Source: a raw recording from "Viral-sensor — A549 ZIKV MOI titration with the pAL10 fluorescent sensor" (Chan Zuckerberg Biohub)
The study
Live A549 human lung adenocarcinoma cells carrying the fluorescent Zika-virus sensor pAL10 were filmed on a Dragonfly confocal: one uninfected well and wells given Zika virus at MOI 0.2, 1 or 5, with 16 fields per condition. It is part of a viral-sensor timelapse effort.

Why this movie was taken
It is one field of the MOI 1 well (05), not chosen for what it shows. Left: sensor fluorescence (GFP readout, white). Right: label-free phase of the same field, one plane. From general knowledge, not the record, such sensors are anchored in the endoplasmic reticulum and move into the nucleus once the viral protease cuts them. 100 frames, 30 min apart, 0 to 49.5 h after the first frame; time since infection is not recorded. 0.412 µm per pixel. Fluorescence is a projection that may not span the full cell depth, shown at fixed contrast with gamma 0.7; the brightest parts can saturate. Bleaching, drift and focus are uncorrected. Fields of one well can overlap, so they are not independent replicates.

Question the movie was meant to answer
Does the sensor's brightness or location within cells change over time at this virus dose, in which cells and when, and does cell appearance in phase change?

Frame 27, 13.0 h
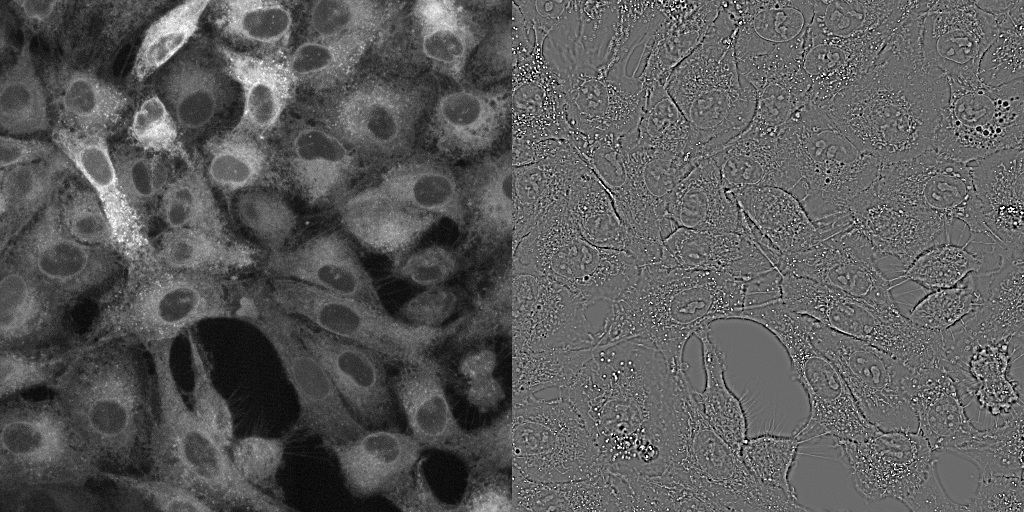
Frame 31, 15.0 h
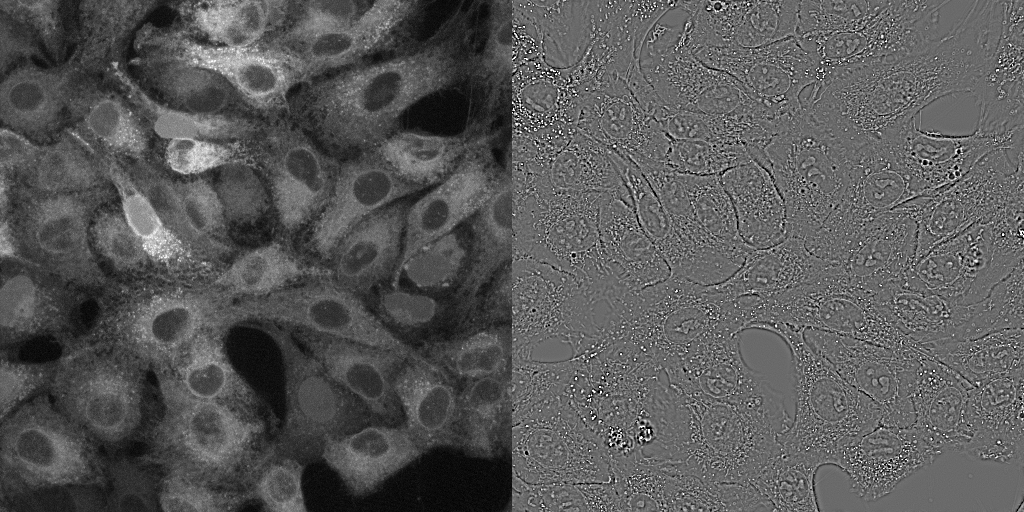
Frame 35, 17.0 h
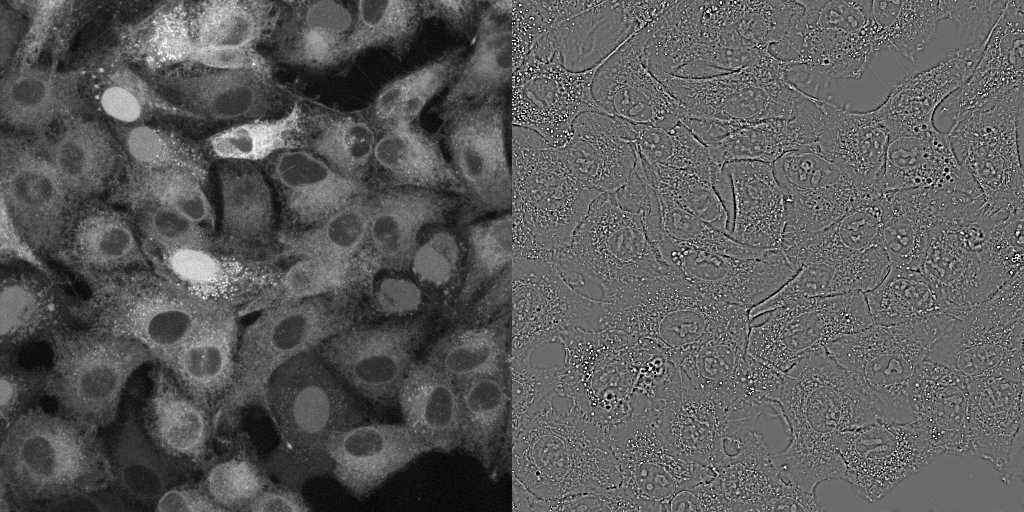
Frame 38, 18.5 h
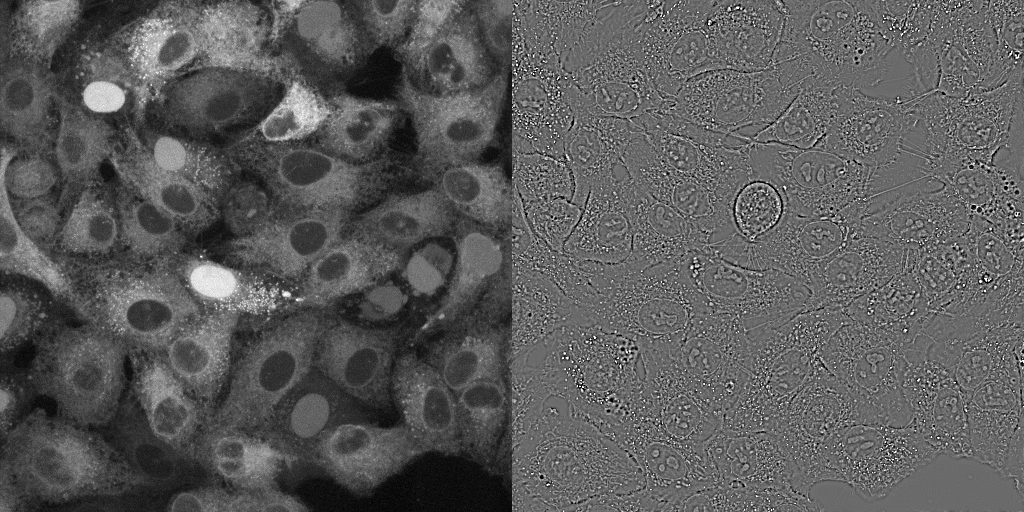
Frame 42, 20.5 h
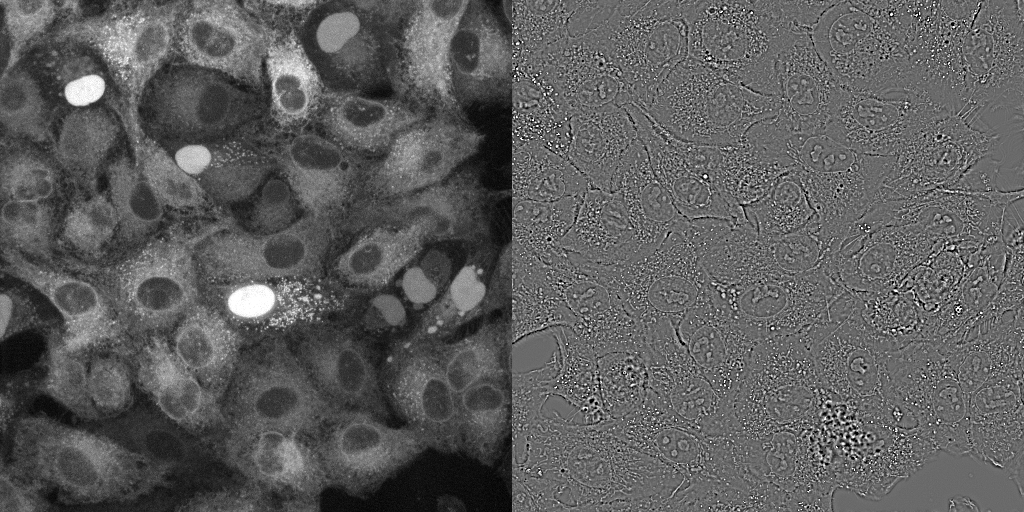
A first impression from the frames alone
Protease-positive cells stay a minority for more than 30 h at nominal MOI 1. Seen: several cells fill their nuclei at about 14-17 h. Afterwards only isolated new onsets appear, and most cells keep dark nuclei and continue dividing to 49.5 h. Established: random uptake at a true MOI of 1 predicts about 63% infected, and newly released virus should normally add more. Inference: interferon-protected bystanders, a lower effective MOI in these cells, or a sensor that reports only strongly infected cells could each explain the plateau.

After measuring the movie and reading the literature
Sensor-positive cells stay a minority at nominal MOI 1
In one well given a nominal dose of one Zika virus per cell, about one nucleus in six to one in three had the virus sensor inside it at the moments counted, and new cells lit up less often after the first day, but the movies cannot say why.

What cannot be decided comes first. The cause of the plateau needs a titre on these cells, antigen staining, interferon blockade and a dose series. None is available: the one MOI 0.2 field holds no cells and the record gives no titration.

What is seen is simple. In the main field, filled nuclei were 8 of about 47 at 17 h, 8 of 48 at 24.5 h, 12 of 56 at 37 h and 8 of 45 at 49.5 h. Two other fields of the same well gave 18 of 49 and 8 of 53 at one late frame; a third looked similar. These are single-observer counts from one well. An uninfected field showed no sustained filling comparable to this.

New fillings become rarer but continue. From montages I accepted about 31 in frames 28-48 and 14 in frames 56-94 over four fields, 9 and 3 of them in the main movie. The reader's 'isolated new onsets' therefore fits this field but not field 002000, with 5 late of 14. An apparent silent interval between two bouts weakened when I looked again: fillings near frames 48 and 56 left only a short gap, so I do not claim two infection cycles.

Prevalence also hides turnover. About 13 positive nuclei convincingly vanished, 7 in field 002000. One dark-nucleus cell was followed through division at frames 52-54, but division in most negatives was not counted, and one positive cell also appears to pass through mitosis into two filled nuclei. Loss and growth thus contribute by an unknown amount.

My best guess, an inference, is a low effective dose: 15-37% filled corresponds to multiplicity of about 0.16-0.46 under random uptake. Interferon could explain the later slowing; A549 respond to Zika through RIG-I, though infection at 24 h was similar without it, and interferon pretreatment cuts infection. Missed weak infections remain possible because fluorescence falls late, more in the infected fields than in the single control, and the projection may not span the whole cell.

The nearest readout, an ER-anchored protease reporter entering nuclei, is published for dengue in U2OS cells, and percent infected A549 at MOI 1 is reported in fixed cells and varies with virus clone. What is left as new is the live onset tally. Incomplete infection at a nominal MOI of 1 is ordinary, so interest is low.

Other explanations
1) Interferon-protected bystanders, about 0.25 as main cause, and plausible as an added limit on late onsets. For: onset rate falls; A549 make interferon on ZIKV infection through RIG-I and RIG-I loss raises virus from day 3 at MOI 0.1 (PMC7349056); IFNβ pretreatment cuts E-positive A549 3.1-8.8-fold (PMC7290589). Against: infection at 24 h was similar with or without RIG-I in PMC7349056; first fillings are already a minority; late onsets continue. Not tested here.
2) Sensor misses weak infection or low expressors, about 0.2. For: sensor level varies between cells and fluorescence falls late. Against: some dim cells fill visibly (main frames 58 and 65). Untested without antigen stain.
3) Counting, projection or turnover alone, about 0.05. Losses (~13) and dividing negatives lower prevalence, but the first fillings alone are a minority. The projection may not span full depth, so bright cytoplasm over a nucleus can hide or mimic weak filling; it could shift the percentages but is unlikely to hide bright filled nuclei in most cells.

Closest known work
Nearest in readout: PMC9640912 (opened, passages), FlavER ER-anchored GFP-NLS protease reporter, live U2OS, DENV MOI 10, nuclear entry from about 8 hpi over 20 h. Same readout type; differs in virus, cell, dose and length; no prevalence curve in the passages read. PMC12336820 (opened, passages): same family, DENV MOI 10, entry from about 12 hpi, to 24 hpi.
Nearest in result: PMC6912530 and PMC11253966 (opened, passages): percent 4G2-positive A549 at MOI 1 at 48 h, varying with virus clone; figures not seen, so no values. Fixed cells, no onset times.
PMC7290589 (opened, passages): A549 at MOI 1, E-positive percent at 24 h, cut by exogenous IFNβ, abolished by IRF9 knockout. PMC7349056 (opened, passages): RIG-I-dependent interferon in ZIKV-infected A549, bulk.
Left as new: only the live, single-cell onset counts in A549 with this sensor over 49.5 h.

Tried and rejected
Two infection waves about 15 h apart, proposed in my first draft: the added test filled part of the gap, and the remaining gap is short and post hoc, so it is withdrawn. Automatic dark-nucleus denominator: outlined gaps and missed nuclei; replaced by hand counts. Automatic onset and loss lists: many broken links, edge entries and rounded cells; used only after viewing montages. MOI 0.2 comparison: field empty. Late fall of sensor brightness as an interferon effect: one control, different confluence, bleaching uncorrected; not claimed. Spatial clustering of late onsets: not measured, too few events.

